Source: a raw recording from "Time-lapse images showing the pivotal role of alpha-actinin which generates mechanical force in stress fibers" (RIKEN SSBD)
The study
The authors use mouse C2C12 myoblasts expressing either an shRNA against all four isoforms of the actin crosslinker alpha-actinin (a knockdown) or a non-targeting shRNA. Recordings include confocal time-lapse of stress fibers, FRAP of GFP-actin, and 4-hour phase-contrast movies of sparse cells on fibronectin-coated glass or soft gel.

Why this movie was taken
It is one of several recordings in a single-cell migration assay comparing the two shRNAs and the two substrates; it was not picked for a particular event. These are non-targeting control cells, seeded sparsely on a 2.3 kPa fibronectin-coated polyacrylamide gel and grown overnight. Grey is phase contrast (37 C, 5% CO2); there is no fluorescent marker. Single panel, 0.441 µm per pixel, field 353 x 265 µm; 25 frames, 10 min apart, 0 to 240 min. No stimulus or drug is recorded. Of 7 focal planes 2 µm apart, the sharpest overall is shown throughout. Contrast is fixed, so bright halos can clip; drift and background are uncorrected. Whole-field brightness changes are probably instrumental, and stationary blurred rings or shading are probably optical or out-of-focus material (both inferred).

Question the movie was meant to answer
How do the position and shape of individual control cells on a soft gel behave over 4 hours?

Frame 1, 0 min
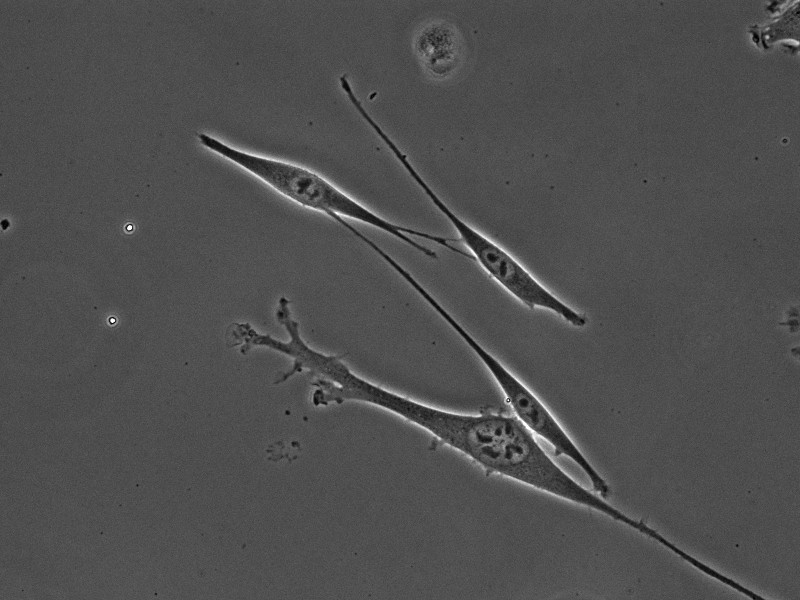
C2C12 myoblasts are muscle precursors that crawl by coupling actin to fibronectin through integrin adhesions: actin polymerisation pushes the front out, myosin II pulls on crosslinked filaments, and the rear must let go. Alpha-actinin bundles those filaments, and these control cells keep it, so they give the baseline for the knockdown. On a 2.3 kPa gel the substrate yields to the pull. In other adherent cells a soft substrate usually means a less developed cytoskeleton, weaker adhesions and less spreading [PMC6369430], though adhesions and fibers cannot be seen here in phase contrast.

After a night on the gel, the cells are attached and strongly elongated. Three are slender spindles, two of them drawn into long processes, roughly 80 µm in one and at least 100 µm in the other, which could be unreleased tails or exploring extensions; a still cannot tell which. The fourth is much larger, at least 260 µm long within the field. It ends in a branched, ruffled set of protrusions, probably its front, and opposite these in a thin process that leaves the field. Its broad nucleus with many nucleoli suggests a flatter or possibly polyploid cell. The cells are not fully solitary: processes reach neighbours, and one spindle lies along the large cell, so contact may steer them. A rounded, granular cell nearby is poorly spread, perhaps dying.

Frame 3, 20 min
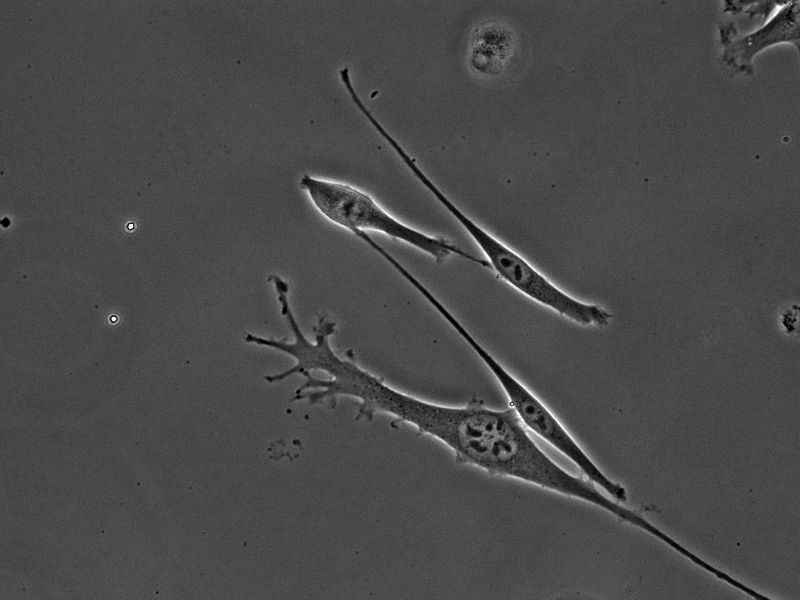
The first spindle has released its rear: within the first 10 min, the end away from its neighbours snapped in by about 50 µm, then stayed put. Adhesions there probably gave way under myosin II tension. The body briefly thickened, then flattened, while the nucleus moved roughly 20 µm toward the end facing its neighbour, which held its place and broadened into a ruffled front.

The other two spindles have not let go that way. In the upper one, the tip opposite the long process advanced about 11 µm and ruffled while the process tip stayed nearly fixed, so the process now looks like an unreleased tail. The lower spindle's process runs to the first cell's edge, where that cell hides its tip. Its visible length kept its line on the gel while the first cell slid past, so it was probably not towed.

The large cell extended one branch, retracted another and moved its nucleus about 7 µm toward them, supporting that end as its front. The rounded cell shifted about 25 µm without visible protrusions, probably carried passively.

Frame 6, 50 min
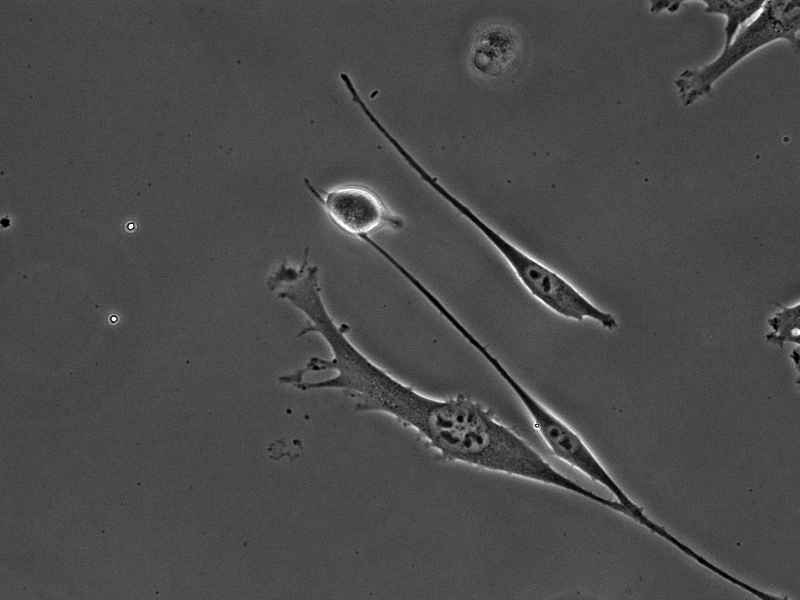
The first spindle has abruptly given up its spread shape. Until 40 min it was still pushing its front about 20 µm further along the neighbouring spindle, with its nucleoli visible; by 50 min it had rounded around its nearly stationary nucleus, leaving short processes and drawing that front in by roughly 50 µm. This could be mitotic rounding, in which cells dismantle adhesions and stiffen their cortex, or a contractile collapse after adhesion loss. No chromosomes are discernible, so only division or respreading would tell.

The other two spindles each moved their nucleus about 14 µm away from the long process. The upper one's process tip barely moved, so the process stretched, as expected of an anchored tail. A thin strand now emerges beyond the rounded cell, in line with the lower spindle's process. That process therefore probably passes beneath its neighbour and is held by the gel on the far side.

The large cell consolidated several branches into one broad ruffled lobe and a smaller fork. Its nucleus advanced about 14 µm although the outermost branch retracted, so its body is catching up with a front being remodelled.

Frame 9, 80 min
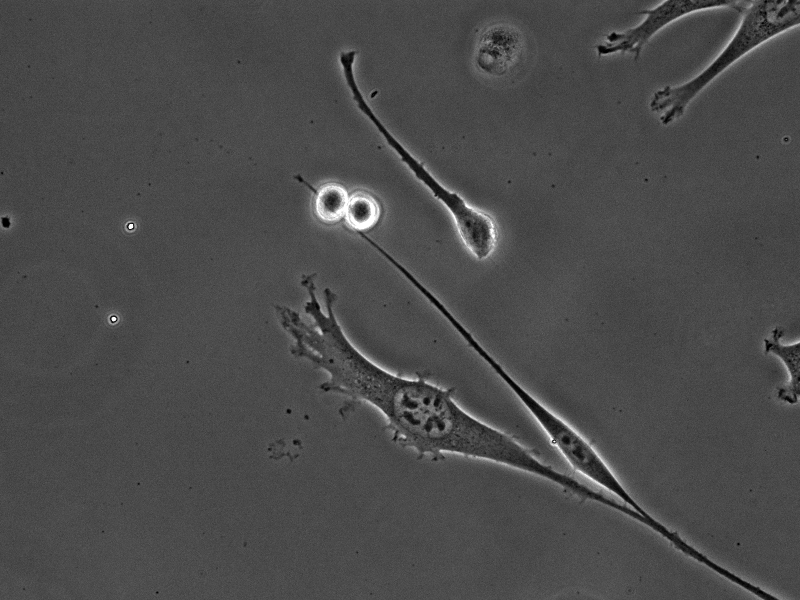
The first spindle has divided, so its rounding at 50 min was mitotic. It became a sphere at 60 min, was cleaved by 70 min, presumably by an actomyosin ring, and by 80 min forms two adjoining round daughters that have not respread. The lower spindle's process still appears to run beneath them, its far end showing beyond the daughters, so it kept its hold while its neighbour divided on top of it.

The upper spindle reversed polarity, correcting my reading of its long process as a tail. Its nucleus first backed up about 13 µm toward that process; then, between 70 and 80 min, the opposite, formerly ruffling end snapped in by roughly 55 µm and the body thickened. The process tip meanwhile advanced about 11 µm and broadened. Rear adhesions probably failed under myosin tension, as in the first cell.

The large cell's nucleus advanced about 18 µm while its fork retracted and its branches reorganised, so body translocation outpaced net front advance.

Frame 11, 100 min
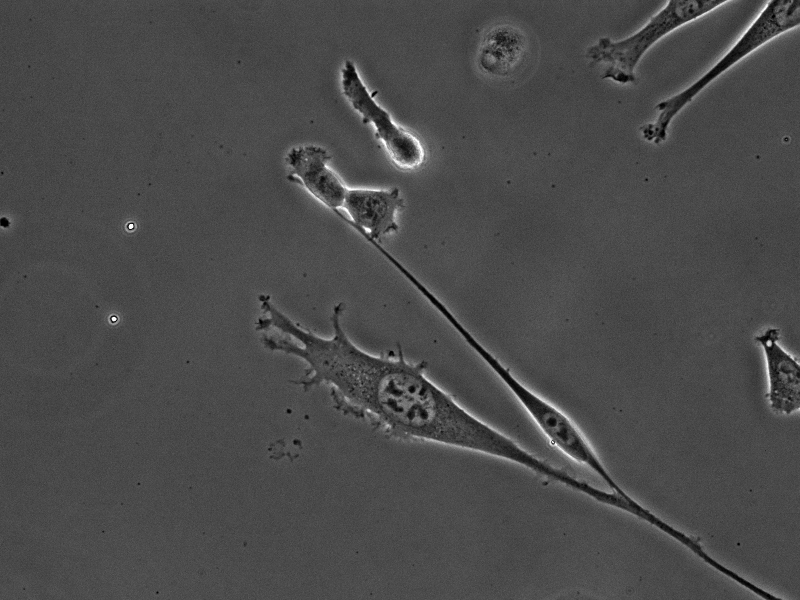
The daughters are rebuilding adhesions and leaving mitosis. Both were still round at 90 min, but by 100 min each had flattened and pushed a ruffled edge away from its sister, probably through renewed integrin adhesion and actin polymerisation. They still touch at a narrow waist; phase contrast cannot distinguish a cytokinetic bridge from simple contact. The lower spindle's process can now be followed along their edges, supporting contact alongside them.

The upper spindle kept hauling its body toward the anchored process: its rounded rear came in about 50 µm over two similar steps, halving its length as the process thickened. Its tip held, then slipped back about 5 µm, so contraction, not front protrusion, drives this movement.

The lower spindle's nucleus turned back about 10 µm toward its long process, so that process is not a settled tail. The large cell's outermost front and nucleus each advanced roughly 8–10 µm, so body and front now keep pace while branches turn over.

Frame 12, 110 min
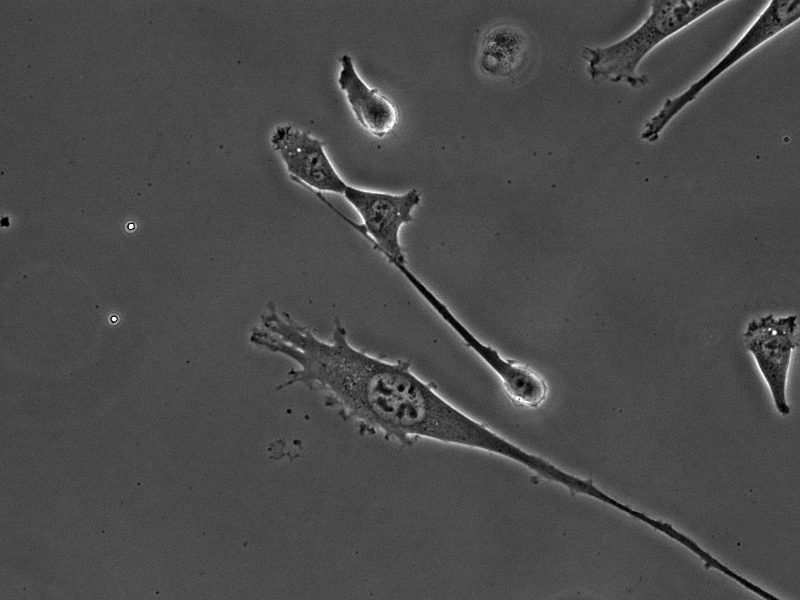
The lower spindle has now let go of its rear. The end lying along the large cell snapped in by 60 µm or more within one interval, rounding up around the nucleus, which moved about 22 µm toward the long process. That process held its tip beside the daughters and thickened, probably taking up the body's cytoplasm as myosin II shortened the cell. This corrects my 50 min reading of its direction: in this spindle, as in the upper one, the long process is the anchor toward which the body is hauled. The large cell's process was not dragged along, so any adhesion between the two was weak.

The upper spindle's rear came in another 20 µm or so while its tip edged forward slightly.

The daughters flattened further and show distinct nucleoli, consistent with nuclei rebuilt after mitosis. Their nuclei moved apart while a narrow connection persisted, and one daughter extended along the spindle's process, perhaps guided by it. The large cell's nucleus advanced only about 5 µm as its front branches reorganised.

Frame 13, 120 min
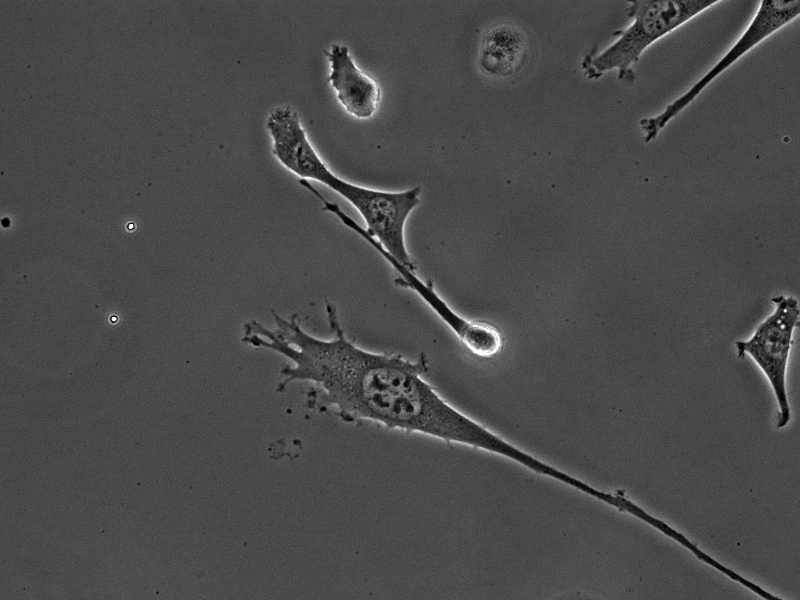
The lower spindle keeps hauling its body toward the process. Its rounded rear moved about 30 µm, less than half the distance of the first release, and swellings appeared along the far part of the process, probably displaced cytoplasm. The tip slipped back about 6 µm, so its adhesions are yielding a little. This repeats the upper spindle's sequence of one fast snap followed by smaller steps, probably as myosin II shortens the remaining cell. The upper spindle's rear moved only about 12 µm while its ruffled tip advanced about 6 µm, so protrusion is beginning to match contraction.

The daughters' nuclei moved about 9 µm further apart, mostly because the upper one advanced, yet the pinched waist became a broad, smooth neck with no visible boundary. They may be overlapping, or the furrow may have regressed, which would leave one binucleate cell. Phase contrast cannot decide, so only later separation will tell.

The large cell's front and nucleus each advanced just 3–4 µm. The cell at the field edge extended a new side arm and its ruffled end advanced about 10 µm.

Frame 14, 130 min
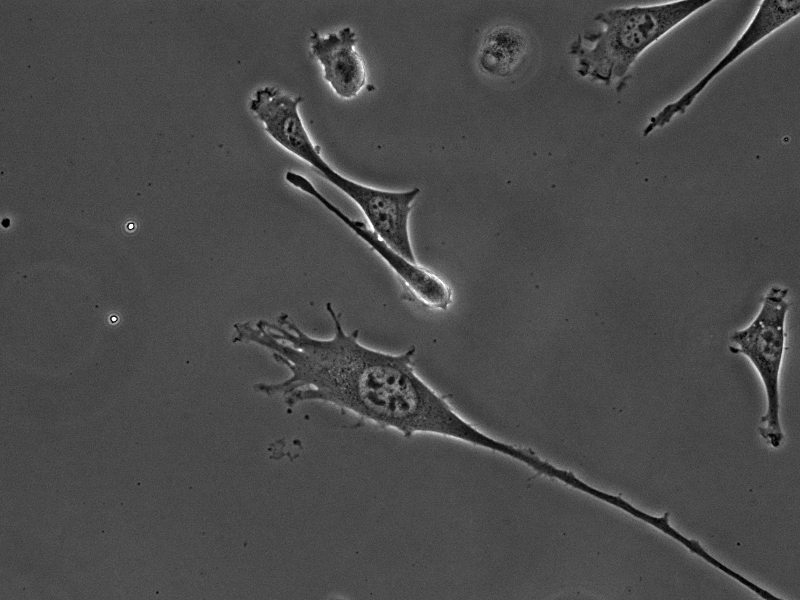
The lower spindle is starting to protrude as well as contract. Its rear came in another 33 µm or so, about as far as in the last step, while the process tip, which had been slipping back, advanced about 7 µm and swelled into a club. The body has become less spherical and bears small ruffles at the rear, so it is probably re-adhering as contraction eases. In the upper spindle, front and rear each advanced about 10–12 µm and the front widened into ruffled lobes; this cell now crawls as a compact unit.

The daughters are pulling apart. The upper nucleus moved roughly 14 µm behind a ruffling front while the lower one stayed put, and the neck between them lengthened and thinned. That favours two cells still joined or overlapping over the regressed furrow I raised at 120 min, but continuity remains unresolved.

The large cell's nucleus moved only about 2 µm and its front about 4 µm, so branch remodelling yields little travel.

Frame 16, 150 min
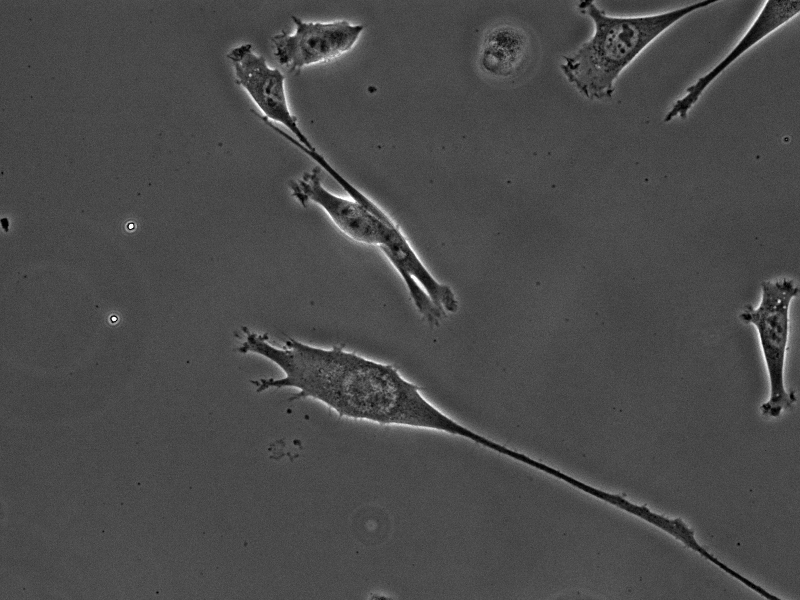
The lower spindle has switched from snapping its rear in to crawling with the rear attached. Its nucleus moved about 27 µm, then about 15 µm, along the process. The process tip held, then slipped back roughly 6 µm as it broadened into ruffles. The rounded rear respread by 140 min and now stays behind as a flat trailing process, so its adhesions probably resist the pull again.

The large cell is probably entering mitosis. Its many nucleoli, sharp until 130 min, faded at 140 min and are nearly gone by 150 min, leaving a granular nucleus, while its side branches retracted, its margin smoothed and its outermost front gained nothing. In other vertebrate cells, nucleolar remodelling dominates the earliest prophase [PMC8823707].

The daughters separated further, their nuclei now about 87 µm apart, up from about 54. The lower one moved backward and lost its side corner. A fine process now lies beside the upper daughter's tail with its own free end, favouring two overlapping cells over the regressed furrow considered at 120 min, though a residual bridge cannot be excluded.

The upper spindle turned sideways, its ruffled end now beside the upper daughter; contact is possible but unproven as the cause.

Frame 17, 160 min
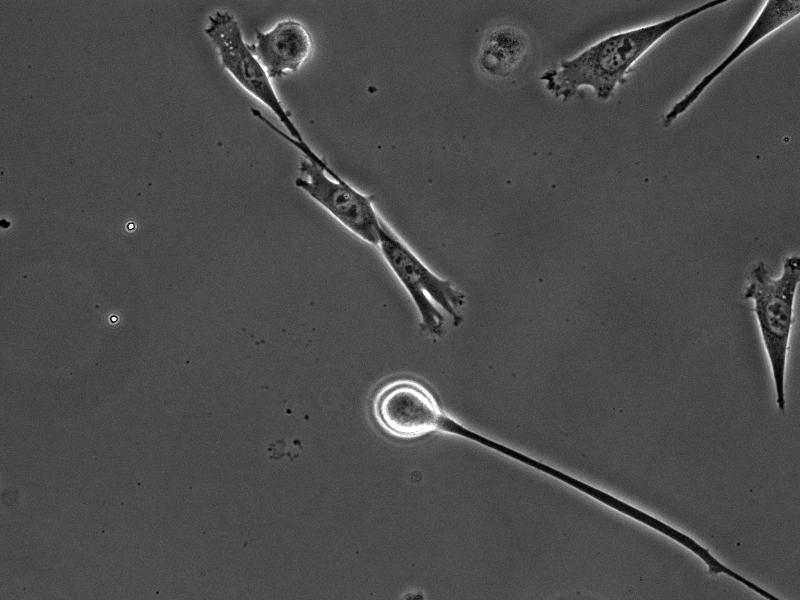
The large cell has rounded up, probably for mitosis. Within one interval the branched end retracted about 70 µm and the body became a high, phase-bright sphere, shifted some 17 µm toward the still-attached long process. Its nucleoli had already faded from the nucleus at 150 min, which favours mitotic rounding, in which cells first disassemble their adhesions to the matrix [PMC9106588]. Failure of the front adhesions under myosin tension, with hauling toward the process as in the spindles, is less likely; no chromosomes are discernible, so cleavage must decide. Fine specks now lie near the former front, possibly membrane left at adhesions, and the process thickened, perhaps with displaced cytoplasm.

The upper spindle also drew in its pointed end by about 25 µm and partly rounded, still ruffled, as the upper daughter's front advanced roughly 17 µm past it in apparent contact.

The lower spindle and lower daughter moved their nuclei about 6 and 11 µm in opposite directions, leaving a narrow waist between them, so they are sliding out of overlap. The lower one fans two ruffled lobes outward, which suggests a front there.

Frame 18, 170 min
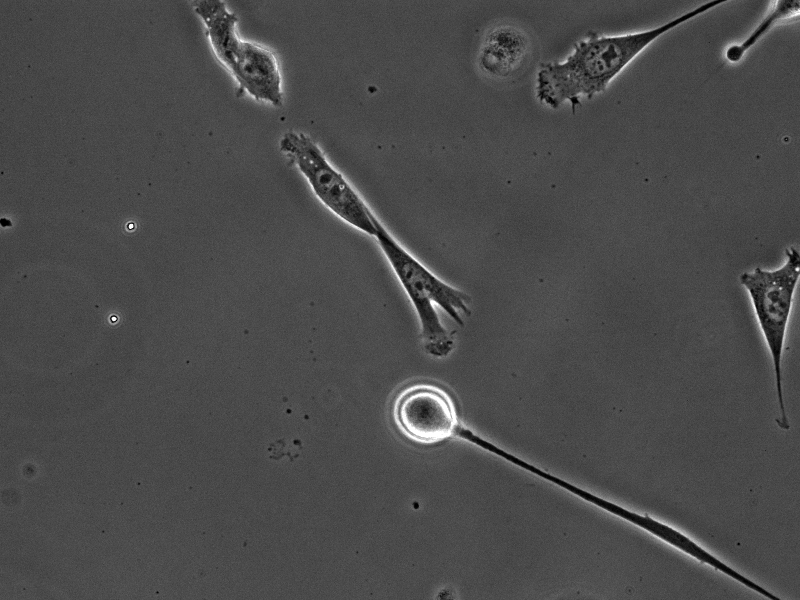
The daughters are now clearly two cells. The upper daughter's tail let go of the lower spindle, retracting about 60 µm and leaving a cell-free gap of about 15 µm, which rules out the regressed furrow raised at 120 min and leaves no visible bridge. The fine process beside that tail also disappeared. The upper spindle, probably the lower cell of the overlapping upper pair, flattened and showed its nucleoli again, so its rounding was a transient loss of spreading.

The lower spindle and lower daughter kept separating, their nuclei moving about 11 and 9 µm apart in opposite directions. The daughter extended one lobe about 10 µm while the other thinned into spikes, as if one front is winning.

The large cell stayed spherical and uncleaved, as a mitotic cell does before its furrow forms. It shifted only about 8 µm toward its process, where a swelling suggests displaced cytoplasm. The process is still attached, so rounding has not detached every part of the cell from the gel.

Near the field edge, another cell's process snapped in about 43 µm, ending in a bulb with a faint trailing strand, probably a retraction fibre.

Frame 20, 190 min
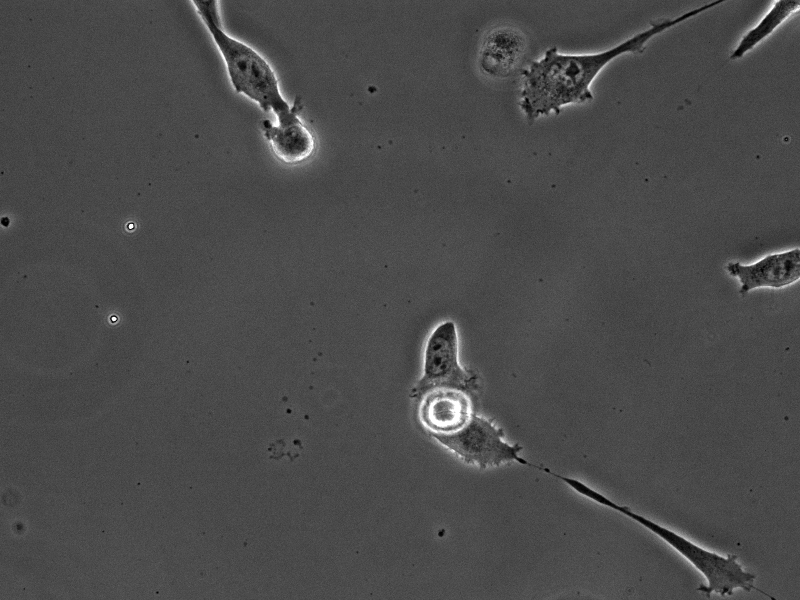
The large cell has divided, confirming that its rounding at 160 min was mitotic. By 180 min a furrow had split the sphere into two round daughters; by 190 min the one joined to the old process had flattened with a spiky edge, while its sister stayed round, so re-adhesion is asynchronous. The swelling in the process spread into a ruffled lobe and moved outward as its link thinned to a beaded strand. With no nucleus discernible there, it may be cytoplasm being pinched off.

The lower spindle and lower daughter have separated completely. Their facing ends came in about 30 and 25 µm by 180 min, probably recoiling as adhesion between them failed. The spindle then touched the upper spindle and partly rounded. The daughter drew in its spiked lobe and rear, its nucleus following the winning lobe about 40 µm to the dividing cell.

At the field edge, another cell's tail snapped in by about 65 µm after 180 min.

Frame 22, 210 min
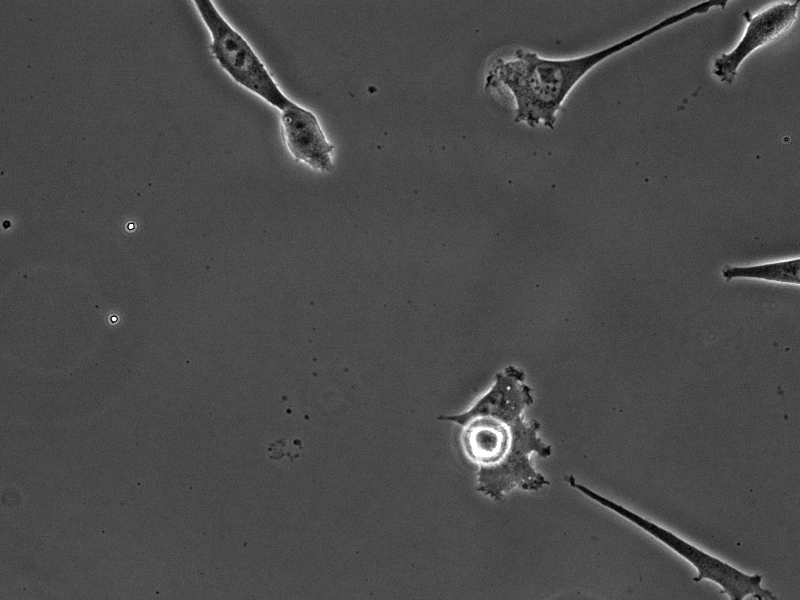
The large cell's division seems to have left part of its cytoplasm behind, at least for now. The beaded link between the flattened daughter and the old process had broken by 200 min: the process kept only a fine strand that stops about 4 µm short of the daughter, though a thread too thin to resolve cannot be excluded. The process's near end hardly recoiled and carried a small ruffled knob by 210 min, so the piece is still adherent and its actin active. No nucleus is visible in it, supporting the pinching-off suspected at 190 min, unless one lies beyond the field.

The flattened daughter spread ruffled lobes. Its sister is still round, shifting about 23 µm, perhaps carried by its neighbours. Against them, the earlier division's lower daughter drew its free end in by about 24 µm, leaving fine retraction fibres, then ruffled on a new side.

The lower spindle respread with its front facing away from the upper spindle, whose nucleus backed off about 11 µm. Contact inhibition of locomotion could explain this, though they still touch.

Another cell pushed ruffles across a rounded, granular cell; overlap and engulfment cannot be distinguished.

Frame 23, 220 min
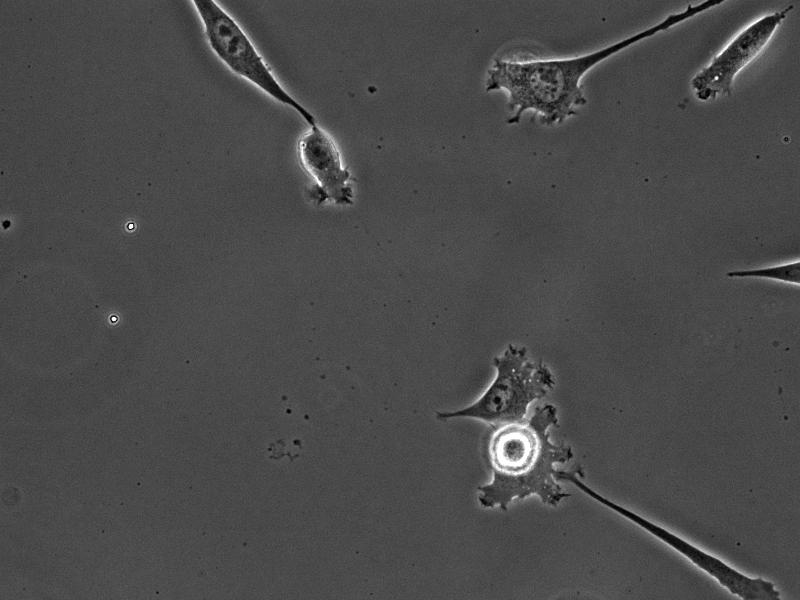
The lower spindle is crawling away from the upper spindle, but their contact has not let go. Its ruffled front advanced about 18 µm and its body about 14 µm, while the upper spindle's facing end was drawn out into a thin strand and its nucleus backed off another 7 µm or so. Cell–cell adhesion is probably resisting two opposed pulls; this fits contact inhibition of locomotion, but does not prove it.

The earlier division's lower daughter now has clear polarity: its new ruffled side gained about 10 µm while its opposite pointed process held, anchored. It also parted partly from the large cell's flattened daughter. The latter's lobes and the abandoned process's near end met again; whether they merely touch or have re-fused is unclear. The process still shows no nucleus.

The round sister shifted about 14 µm without protrusions, probably carried on its flattened neighbour. Still unspread 40 min after cleavage, it re-adheres more slowly than the first daughters.

